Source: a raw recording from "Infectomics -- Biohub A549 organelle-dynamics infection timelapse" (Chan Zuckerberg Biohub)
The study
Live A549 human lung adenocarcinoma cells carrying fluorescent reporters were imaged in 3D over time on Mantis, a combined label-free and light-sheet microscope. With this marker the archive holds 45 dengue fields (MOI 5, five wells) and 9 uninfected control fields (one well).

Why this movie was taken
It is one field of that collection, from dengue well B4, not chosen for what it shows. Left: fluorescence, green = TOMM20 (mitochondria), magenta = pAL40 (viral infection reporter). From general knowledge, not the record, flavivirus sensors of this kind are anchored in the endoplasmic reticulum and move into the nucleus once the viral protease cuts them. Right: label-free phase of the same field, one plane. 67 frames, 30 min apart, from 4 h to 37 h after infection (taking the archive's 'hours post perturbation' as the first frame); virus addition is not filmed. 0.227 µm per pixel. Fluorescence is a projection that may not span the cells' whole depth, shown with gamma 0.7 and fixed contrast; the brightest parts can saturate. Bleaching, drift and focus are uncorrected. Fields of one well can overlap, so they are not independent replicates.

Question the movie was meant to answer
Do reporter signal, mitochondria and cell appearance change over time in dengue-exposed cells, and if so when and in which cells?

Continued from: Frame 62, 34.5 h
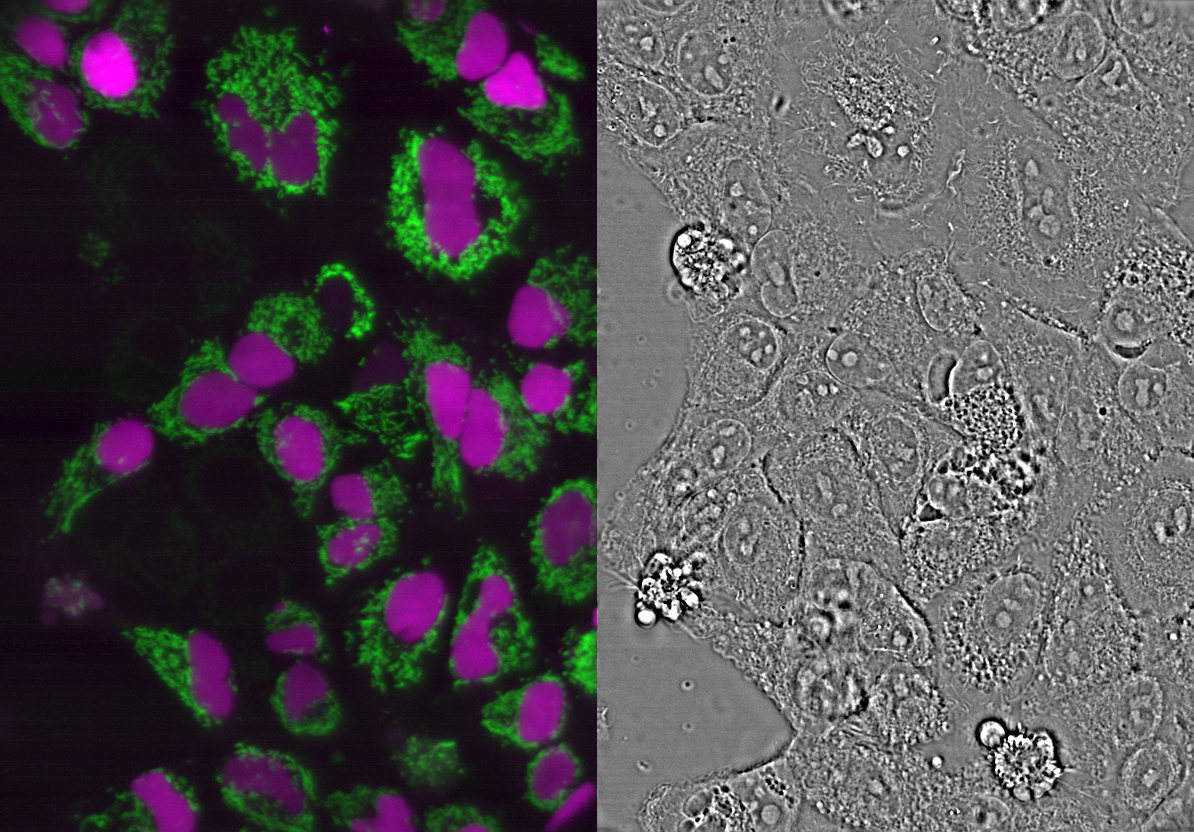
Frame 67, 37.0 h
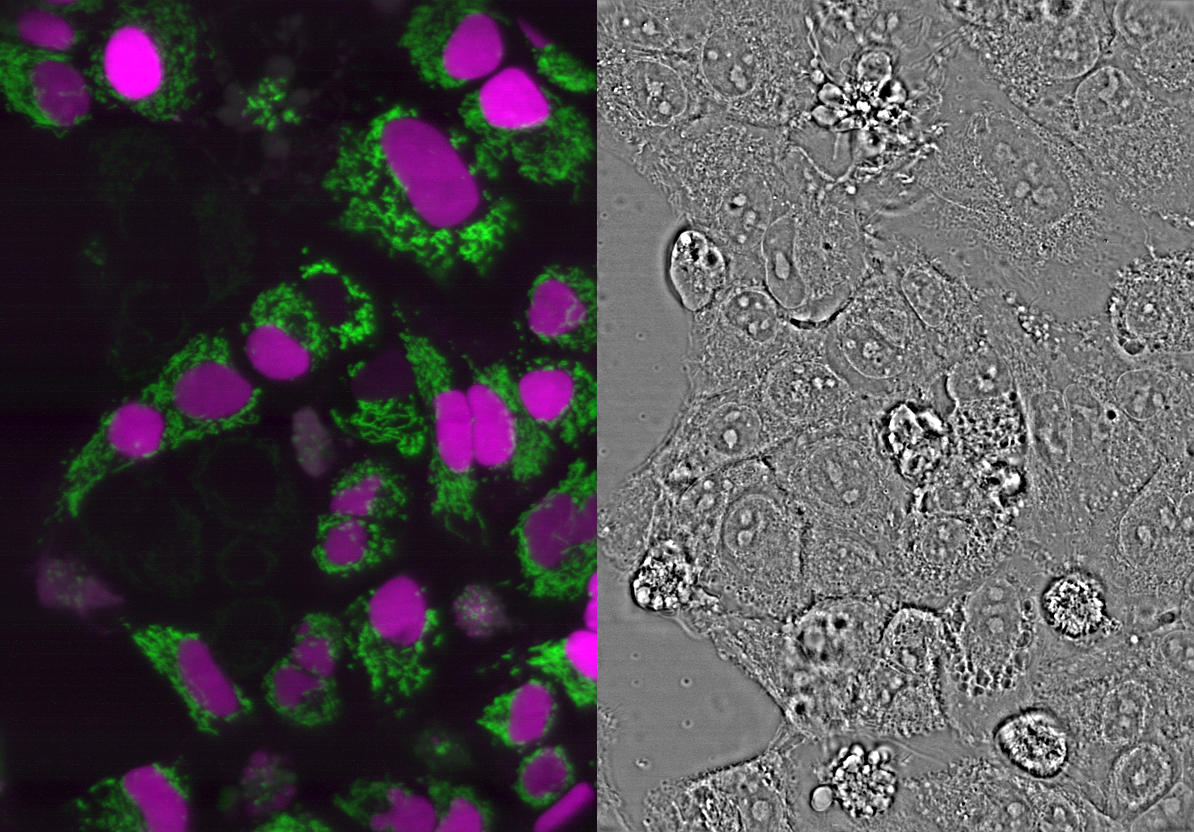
Death accelerates at the end of the movie: four responders die within about 1.5 h. The upper cell with the lobed nucleus has lost its pAL40-filled nucleus and is blebbing by 35.0 h. A mid-island cell and the lower cell with a dumbbell-shaped nucleus follow by 35.5 h, and a lower-edge cell by 36.0 h. Each kept an intact nucleus and a TOMM20 network until the frame before, so execution takes less than about 30 min, again apoptosis-like. TOMM20 then collapses into dots, and pAL40 disperses through the blebs. The blebs of the lobed cell swell into balloons, and two older corpses become smooth bodies, probably secondary necrosis because no phagocytes clear them.

Sublethal swelling continues. The dumbbell cell's sister stays full of vacuoles with short TOMM20 rods between them, while the right-edge responder's vacuoles shrink. A nearly reporter-dark lower cell balloons at 36.0 h and is flat again by 37 h, so surface swelling can be reversible. No division is evident now. Surviving responders keep filled nuclei; their mitochondria are threadlike in many cells but short in the giant cell's remaining daughter. Sensor switching therefore precedes most of these deaths by hours. Uninfected fields of the same experiment still have dark nuclei and only isolated corpses at this age, which ties the switch to dengue exposure and makes infection a likely contributor to the deaths.

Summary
TOMM20 outlines the mitochondrial network of these A549 cells. pAL40 should enter the nucleus once the dengue protease cuts it from the ER. At 4 h pAL40 is mainly cytoplasmic. The left-edge nucleus fills by 7 h, more follow from 8.5 h, and most labelled nuclei are filled by about 16 h. Late switchers follow: half of the granular group at about 17–20.5 h, the giant cell's two daughters at 18–24 h, and the mid-island cytoplasmic pair at about 24 and 30–34 h. The cells keep dividing until 27 h. Mitosis disperses the nuclear pool, and daughters of filled mothers regain it within about 30–60 min, whereas daughters of cytoplasmic mothers stay unfilled for hours. Division therefore does not by itself load the nucleus, though it complicates timing. Mitochondria scatter in mitosis, as short pieces in the giant cell, then return to threads. Blebbing, apoptosis-like death begins at 20.5–21 h, recurs from 26 h and accelerates at 34–36 h. Some cells vacuolate from about 28 h, partly reversibly. At 37 h many responders survive with filled nuclei and mitochondria that are still threadlike in many of them.

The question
Largely answered for the reporter. It changes from cytoplasmic at 4 h to nuclear in under half of the labelled cells at 10 h and most at 16 h, with times differing between cells. A second dengue field switches over the same hours, while in four uninfected fields, all from one well, pAL40 stays outside the nuclei to 37 h. Switching therefore goes with dengue exposure, and its onset fits a similar ER-anchored sensor that moves from about 8 h, never in mock cells (PMC9640912). Mitochondria show no common response to switching: overall thread length does not separate this field from the uninfected ones, although dengue protease can cut mitofusins in A549 cells (PMC4696832). Lasting loss of the network comes with death, local gaps come with vacuolation, and the giant cell's daughters end with short pieces. Cell appearance changes late: one corpse at 24 h and several by 37 h, mostly responders whose nuclei had filled hours earlier, but also two cells that never visibly switched. The uninfected fields show only isolated corpses and still contain mitotic cells at 37 h, so dengue probably promotes death and may end division. Because most labelled cells had switched, this field cannot link death to switching cell by cell, and reporter-dark cells cannot be scored.

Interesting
1. Cells with nuclear pAL40 complete mitosis, for example at 11–12 h and 16–17.5 h. Infected cells may pass viral RNA and protease to both daughters, spreading infection without new entry. The divisions are certain; inheritance of virus is a guess. Lineage tracking with viral RNA or NS3 staining, plus entry-blocking antibody, would test it.

2. The giant cell's two daughters diverge after division at 14 h, although both fill their nuclei with pAL40 between 18 and 24 h. One has several nuclear lobes and dies by 35 h, while its single-nucleus sister survives to 37 h. Missegregation may sensitise a cell to death. The lobes are fairly likely, the link is weak from one pair. A DNA label and matched uninfected polyploid cells would test it.

3. Large vacuoles displace mitochondria in the dumbbell-nucleus cell by 29 h, then shrink by about 32 h as threads return; a right-edge responder swells at 33 h and subsides by about 35.5 h. This could be recoverable ER or endosome swelling. Reversal is well supported, the compartment is unknown. ER and endosome markers, with PIKfyve or protease inhibitors, could identify it.

